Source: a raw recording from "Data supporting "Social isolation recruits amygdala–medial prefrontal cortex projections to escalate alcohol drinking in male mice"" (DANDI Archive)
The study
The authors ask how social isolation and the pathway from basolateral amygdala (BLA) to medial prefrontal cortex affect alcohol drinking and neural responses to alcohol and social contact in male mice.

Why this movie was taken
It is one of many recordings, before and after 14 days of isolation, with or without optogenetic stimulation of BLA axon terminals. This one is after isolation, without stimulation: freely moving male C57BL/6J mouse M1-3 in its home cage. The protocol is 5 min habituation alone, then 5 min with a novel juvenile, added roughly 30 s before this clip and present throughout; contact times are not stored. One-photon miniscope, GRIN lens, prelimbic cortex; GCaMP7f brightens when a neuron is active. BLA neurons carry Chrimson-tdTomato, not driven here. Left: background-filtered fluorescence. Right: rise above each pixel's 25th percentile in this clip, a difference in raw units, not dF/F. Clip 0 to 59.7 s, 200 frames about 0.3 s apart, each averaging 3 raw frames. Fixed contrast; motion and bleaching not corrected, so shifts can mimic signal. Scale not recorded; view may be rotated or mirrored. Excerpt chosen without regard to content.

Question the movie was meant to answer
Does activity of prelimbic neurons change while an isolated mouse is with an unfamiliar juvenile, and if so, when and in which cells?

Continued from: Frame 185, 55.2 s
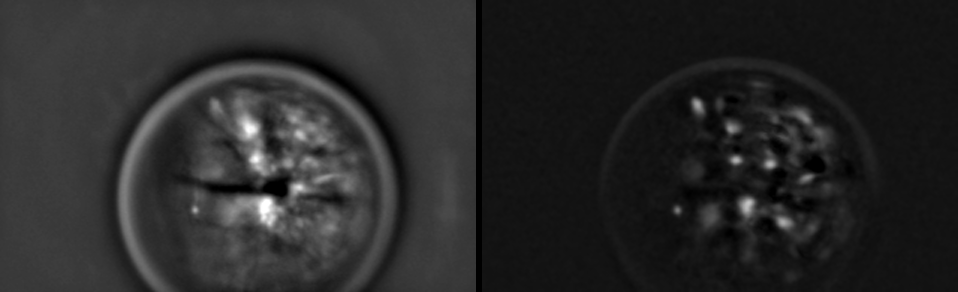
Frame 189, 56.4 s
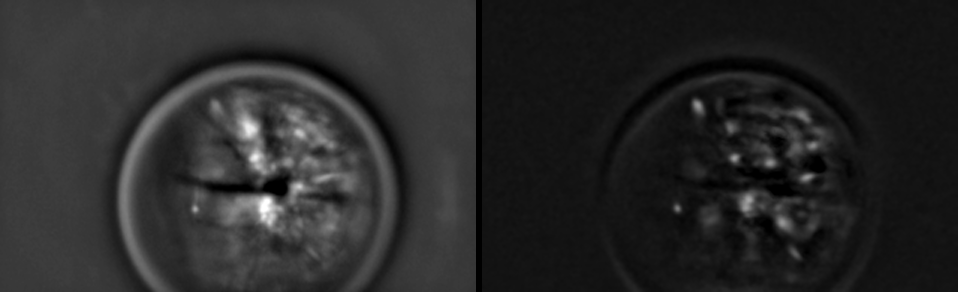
Most of the active prelimbic cells dim together over this second, probably mainly because calcium is being cleared as their firing eases. The cells across the vessel and the one beyond the fading burst had peaked in turn between about 54.0 and 55.8 s, and by 56.4 s they lose some 15 to 30% of their signal. Correcting for sideways motion does not remove the fall. The large vessel darkens along its length from about 55.8 s as the lens rim moves out of register, so a small shift or focus change may deepen it. The burst source also loses its compact peak, extending its decline.

One small source stands apart: beside the persistent dark patch, it emerges at about 55.2 s and strengthens to 56.4 s while its neighbours fade. Rim shifts as large at other times leave this spot unchanged, and it has fired before, so a new burst is likely. The dark patch is itself the site of the lens-edge cell that was bright for the first part of the clip and is now below its baseline. Beyond the burst source, a bright spot gains a surrounding arc, which fits vessel edges or neighbouring tissue better than a soma. Contact remains unknown.

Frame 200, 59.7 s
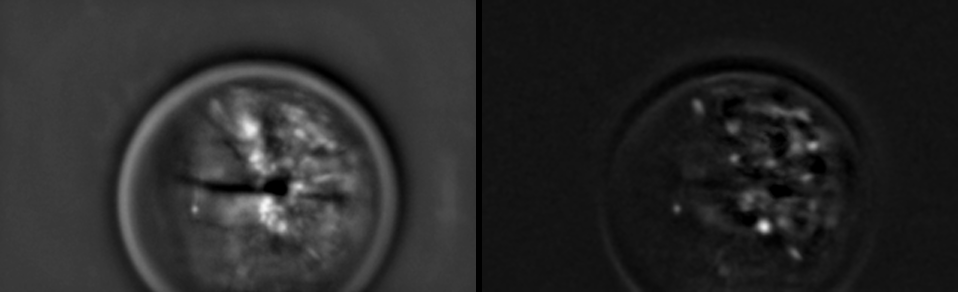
A prelimbic neuron that has fired several times in this clip probably fires another strong burst as the clip ends. Just below the fading burst source, a round, soma-sized cell is barely visible at 58.5 s, distinct by 59.1 s and the brightest in view by 59.7 s, in the filtered fluorescence too. It lies within a fraction of a cell's width of a source that peaked near 11, 30 and 48 s, so it is probably the same neuron. The lens rim shifts as it appears, but a compact source growing this fast fits calcium entry and not the far smaller tissue displacement, and the dark patch deepening beside it is partly a halo of the background filter. The old burst source meanwhile loses its core.

The three cells across the vessel do not return to their peaks when the rim realigns at 57.6 to 58.5 s, and fade further by 59.7 s, as expected when firing tapers and calcium is cleared. The small source by the persistent dark patch dims slightly and then brightens again at 59.7 s, perhaps a second burst, although its timing also follows the rim.

Over this minute, prelimbic cells took turns in staggered bouts without a shared rise. Without contact times or an alone-period comparison, none can be assigned to the juvenile.

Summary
Prelimbic neurons combine thalamic, hippocampal and amygdala input, and calcium entering as they spike brightens GCaMP7f. Over this minute, small groups of cells probably took turns in bouts lasting seconds; onsets were no more bunched in time than chance would give. A cluster on one side of the central vessel and isolated cells across it were active by 4 to 15 s. Firing then passed between neighbours in the cluster, and by 31 to 33 s cells on both sides were bright. A soft source beside the vessel peaked near 35 s and faded over seconds. A neighbour more than half a cell's width away brightened at 45 s, and the soft source's own site fired again, most strongly, at 50 s, then declined while other cells came on at 52 to 55 s. One round cell rose sharply at 59 to 59.7 s at a position that had also been active near 11, 30 and 48 s. The lens rim jolted often, but the tissue moved sideways by less than about a tenth of a cell's width, so displacement explains few of these signals outside the vessel borders; focus changes remain untested.

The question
This movie answers it partly at best. With the juvenile present throughout, individual prelimbic neurons probably change activity, seen most clearly in the cluster and isolated cells at 15.0 s, cells on both sides of the vessel at 33.3 s, the two sources beside the vessel at 45.0 to 50.7 s and the round cell at 59.7 s. In other work, subsets of prelimbic neurons raise or lower their activity around social interaction (PMC11424234). This clip does not show whether the juvenile causes the changes seen here, because it has no alone period and no contact times. The cells can be located but not typed. A group-housed comparison would be needed to attribute anything to isolation.

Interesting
First, neighbouring cells overlap or alternate in bouts of several seconds, as at 15 to 18 s and 26 to 33 s. Averaged over all pairs, nearby cells are neither clearly correlated nor clearly opposed, so these episodes could be chance as well as shifting inputs or local inhibition. I am fairly sure of the turnover but not its cause. Longer traces compared with time-shuffled data, then interneuron silencing, would test it.

Second, some sites are active repeatedly: the round cell's position in about four bouts, the soft source beside the vessel at 35 and 50 s, and the central core early and at 25 s. These may be neurons tuned to a recurring behaviour. My confidence is high for repeated activity and moderate for cell identity. Tracking cells across the session with synchronised behaviour video would test this.

Third, signals fade slowly, typically halving in 4 to 7 s and rarely in less than 3 s, whereas in another in vivo assay the indicator halves in about 0.3 s (PMC10060165). Firing may taper in most cells, or calcium may be cleared slowly from neurons loaded with indicator. I cannot choose between them, so a lasting glow is weak evidence of continued spiking, while a rise lasting seconds is stronger evidence. Simultaneous electrical recording would separate these. The dark patches beside active cells need no vessel dilation: they are mostly sites that fired for much of the clip and are now silent, or halos of the background filter.

